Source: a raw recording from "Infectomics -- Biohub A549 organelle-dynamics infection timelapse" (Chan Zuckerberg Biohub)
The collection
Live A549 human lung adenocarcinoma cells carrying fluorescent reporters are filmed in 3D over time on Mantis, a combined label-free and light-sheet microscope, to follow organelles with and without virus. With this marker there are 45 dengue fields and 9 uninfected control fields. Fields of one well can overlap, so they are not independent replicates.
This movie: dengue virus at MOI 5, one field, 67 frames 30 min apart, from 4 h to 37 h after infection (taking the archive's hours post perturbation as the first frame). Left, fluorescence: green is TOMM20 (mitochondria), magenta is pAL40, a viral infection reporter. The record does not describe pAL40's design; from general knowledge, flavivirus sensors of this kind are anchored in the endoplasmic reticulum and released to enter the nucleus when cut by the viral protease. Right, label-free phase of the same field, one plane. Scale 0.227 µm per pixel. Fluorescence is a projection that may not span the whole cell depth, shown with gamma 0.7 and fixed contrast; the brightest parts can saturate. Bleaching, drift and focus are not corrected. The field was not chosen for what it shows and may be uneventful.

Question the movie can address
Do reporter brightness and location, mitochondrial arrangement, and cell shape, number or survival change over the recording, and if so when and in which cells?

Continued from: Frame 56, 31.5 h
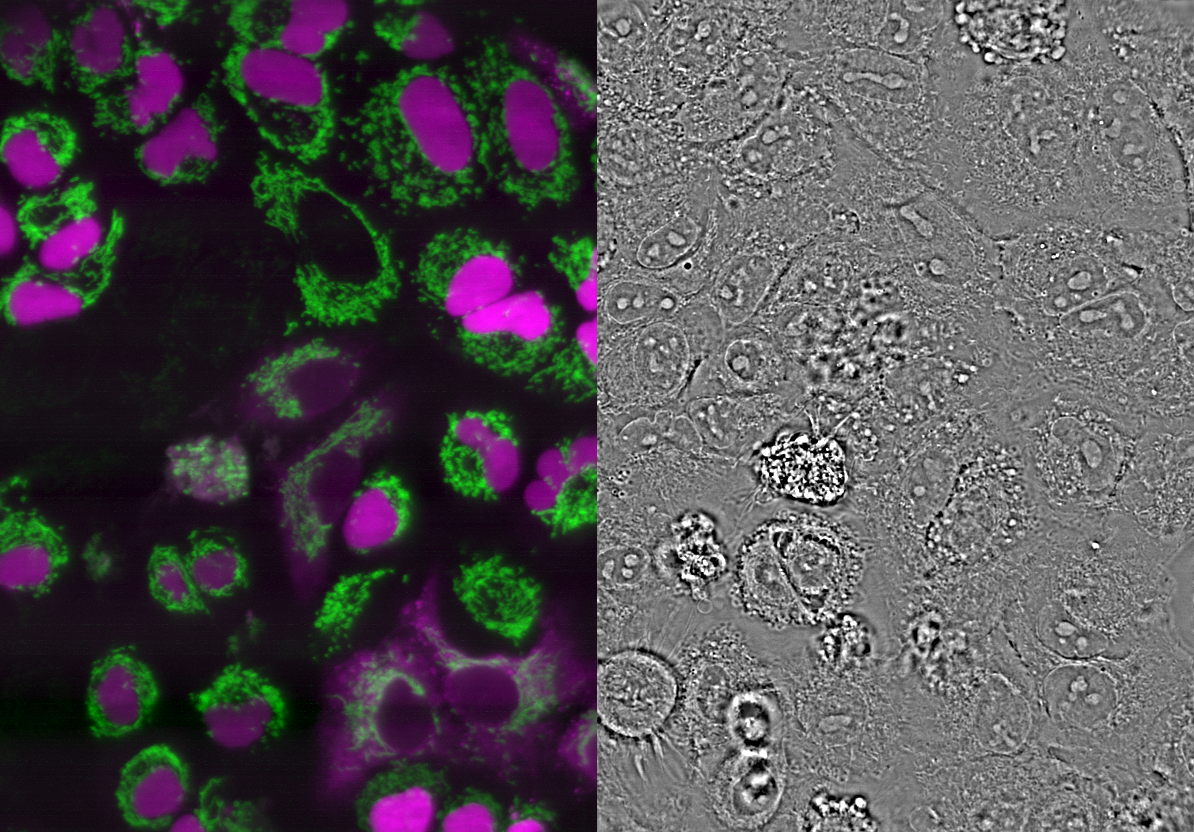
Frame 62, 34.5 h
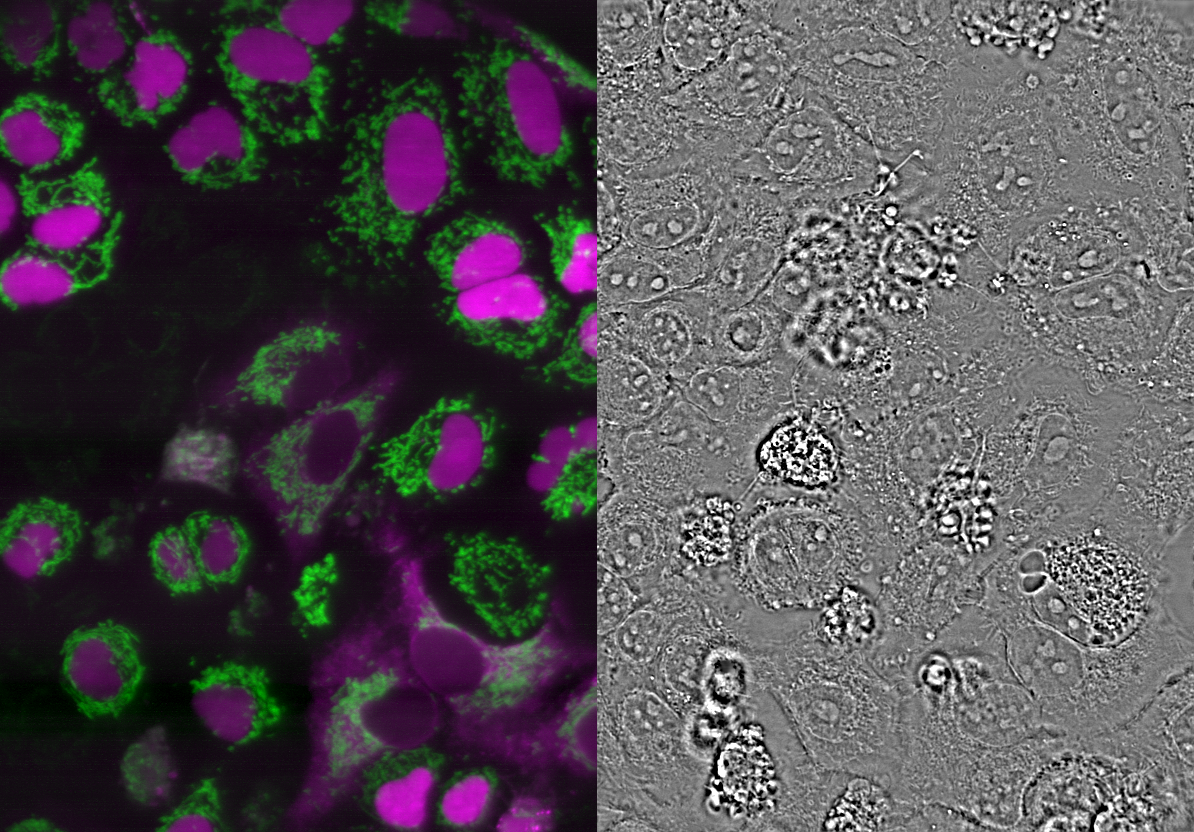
Cells keep dying singly, and among those that express the reporter the deaths still fall on cells with filled nuclei. The positive cell beside the newborns, the first candidate's remaining daughter, holds a filled nucleus until 33.0 h, shrinks around an irregular pAL40 body by 33.5 h, then loses most signal, so both daughters of the earliest activated cell are now dead. A reporter-positive cell at the lower left blebs by 33.0 h, and a strongly positive one at the lower edge collapses from 34.0 h while its two bright neighbours survive. These collapses within 30 to 60 min again fit apoptosis followed by membrane leakage.

The TOMM20-bright, pAL40-poor cell above the newborns keeps threaded mitochondria until 32.5 h, then by 33.0 h leaves scattered fragments and a blebbed mass. Its infection is unreadable, so virus or another stress could be responsible. The bright right-hand pair survives, and the newborns, whose nuclei stay dark, survive too.

Another reporter-poor cell above the lower-edge cluster turns densely granular from 33.5 h and carries blisters by 34.5 h while its mitochondria remain spread, possibly early injury.

Division continues in reporter-poor cells: the rounded cell at the left flattens by 32.0 h with two nuclei in its place by 33.0 h, and a cell above it rounds around a chromosome-like band at 33.0 h and is two daughters by 33.5 h.

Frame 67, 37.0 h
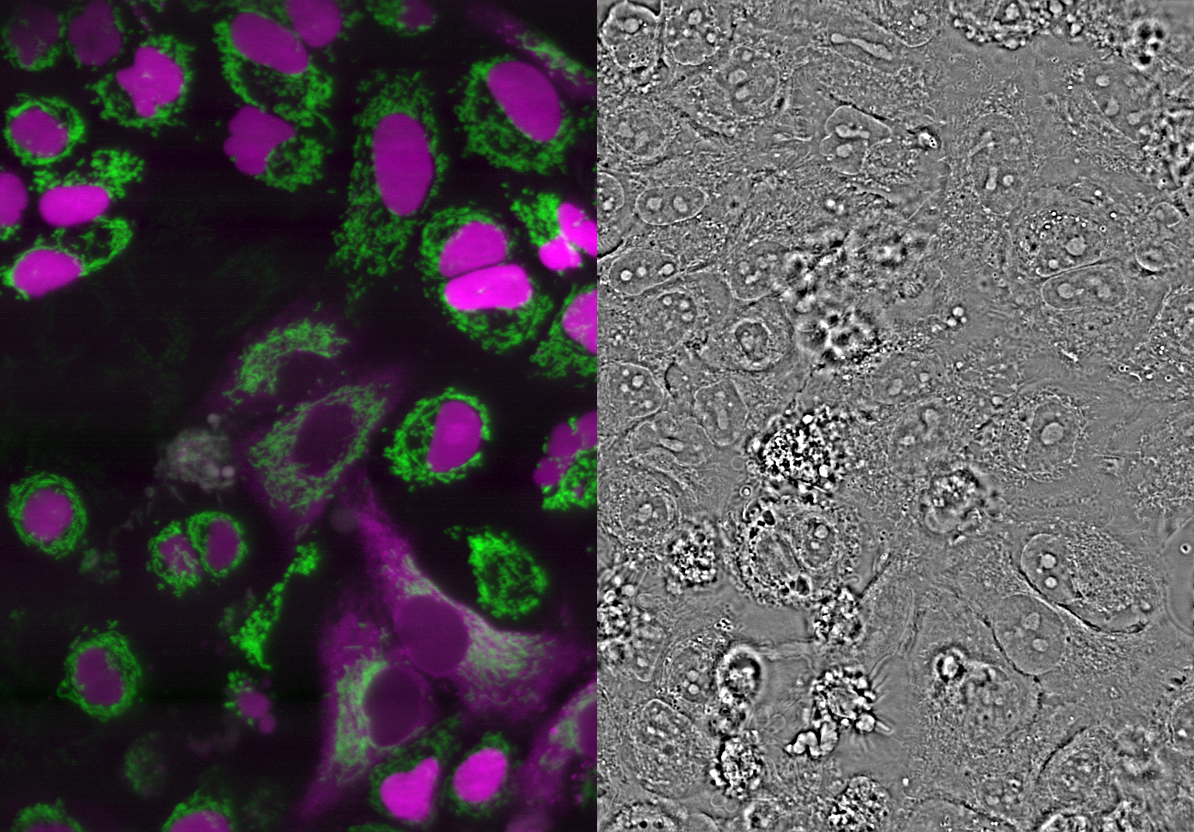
Infection remains asynchronous at 37 h, and cells still fail singly. The moderately reporter-positive cell at the lower left keeps a filled nucleus and perinuclear mitochondria through 36.5 h, then by 37.0 h is a blebbed body with pAL40 in compact lumps and little TOMM20, probably apoptotic. Another blebbed mass appears at the left edge by 35.5 h, with its infection state unreadable.

The granular, blistered cell loses its blisters and most granules by 36.5 h and stays spread with threaded mitochondria, so the early injury I suggested was reversible. The apposed pair left of centre, whose large vacuoles had mostly gone, shows a few again at one border at 37.0 h; its mitochondria persist and its fate is open.

A strongly positive cell at the right edge develops a multilobed nucleus by 36.5 h with mitochondria retained, perhaps abnormal nuclear shaping or early fragmentation. The bright right-hand pair survives. The central newborns' nuclei remain darker than their cytoplasm 19 h after division, still suggesting little cleavage. No clear new division appears; one cell cut off at the lower-right edge is rounded only at 35.5 h, and its outcome cannot be seen.

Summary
Dengue translates its polyprotein at the endoplasmic reticulum and cuts it with the NS2B-NS3 protease. A published ER-anchored sensor of this kind moves to the nucleus from about 8 h after infection (PMC9640912), and pAL40 behaves like one. At 4 h it lay mainly in cytoplasm and puncta. One nucleus brightened about threefold from 5 to 8 h, several followed by 10 h, and lagging partners by 13.5 h, probably as separate infections reached detectable protease levels. By 26 h most expressing cells had filled nuclei and little cytoplasmic signal, consistent with conversion of the reporter. The central newborns and the cells of the lower-edge cluster instead kept dark nuclei, some to 37 h. Cells kept dividing to about 33.5 h, including strongly positive ones at 15.5 to 16.5 h and 26.5 to 27.5 h. From 15.5 h single cells blebbed and lost their signals, probably by apoptosis, and deaths accumulated through 37 h. Both daughters of the first activated cell died, at 26.5 and 33.5 h.

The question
The movie answers this in good part. Reporter location changes clearly and asynchronously: compare 4, 10, 16.5 and 26 h. Two uninfected fields from one well, shown at the same contrast, never fill their nuclei through 37 h, while an infected field in another well does, so nuclear filling goes with infection. Saturation, variable expression and brightness steps shared with uninfected wells, notably near 27 h and 29.5 h, limit brightness measures. Mitochondria fragment in mitosis; otherwise perinuclear networks persist, and apparent shortening in positive cells is not separable from cells with dark nuclei. In other A549 work dengue impairs mitochondrial fusion (PMC4696832), so a modest effect could escape this projection. Shape changes come mainly from division, migration and death. Losses are seen at 15.5, 17.5, 22 to 23, 26.5 to 29.5, 31.5, 33 to 34.5 and 37 h. The sampled uninfected frames show no comparable build-up of blebbed bodies, which links death to infection at field level, though not cell by cell.

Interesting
First, the newborn cells at the centre keep pAL40 lower in nucleus than cytoplasm for 19 h after division, beside positive neighbours and like uninfected cells. They may be uninfected, restrict replication, or express more reporter than the protease can cut. The pattern is clear, its cause is not. NS3 or dsRNA staining and a cleavage-resistant reporter would test it.

Second, strongly positive cells complete mitosis, and their daughters refill their nuclei within about 30 min. Released reporter is probably re-imported, so infection may pass to both daughters; in the first lineage both later died, 7 h apart. I am confident of division, less so of inheritance. A protease inhibitor added before mitosis, then staining daughters for viral RNA, would separate re-import from new cleavage.

Third, death is abrupt and uneven. Cells keep extended mitochondria until the last frame before collapse, and reporter brightness does not predict which die. Yet every death with a readable reporter was in a cell with a filled nucleus, while the few expressing cells with dark nuclei survived. Numbers are small and one reporter-poor cell also died. Faster imaging with caspase and cytochrome c reporters, caspase inhibition and more uninfected fields would test it.

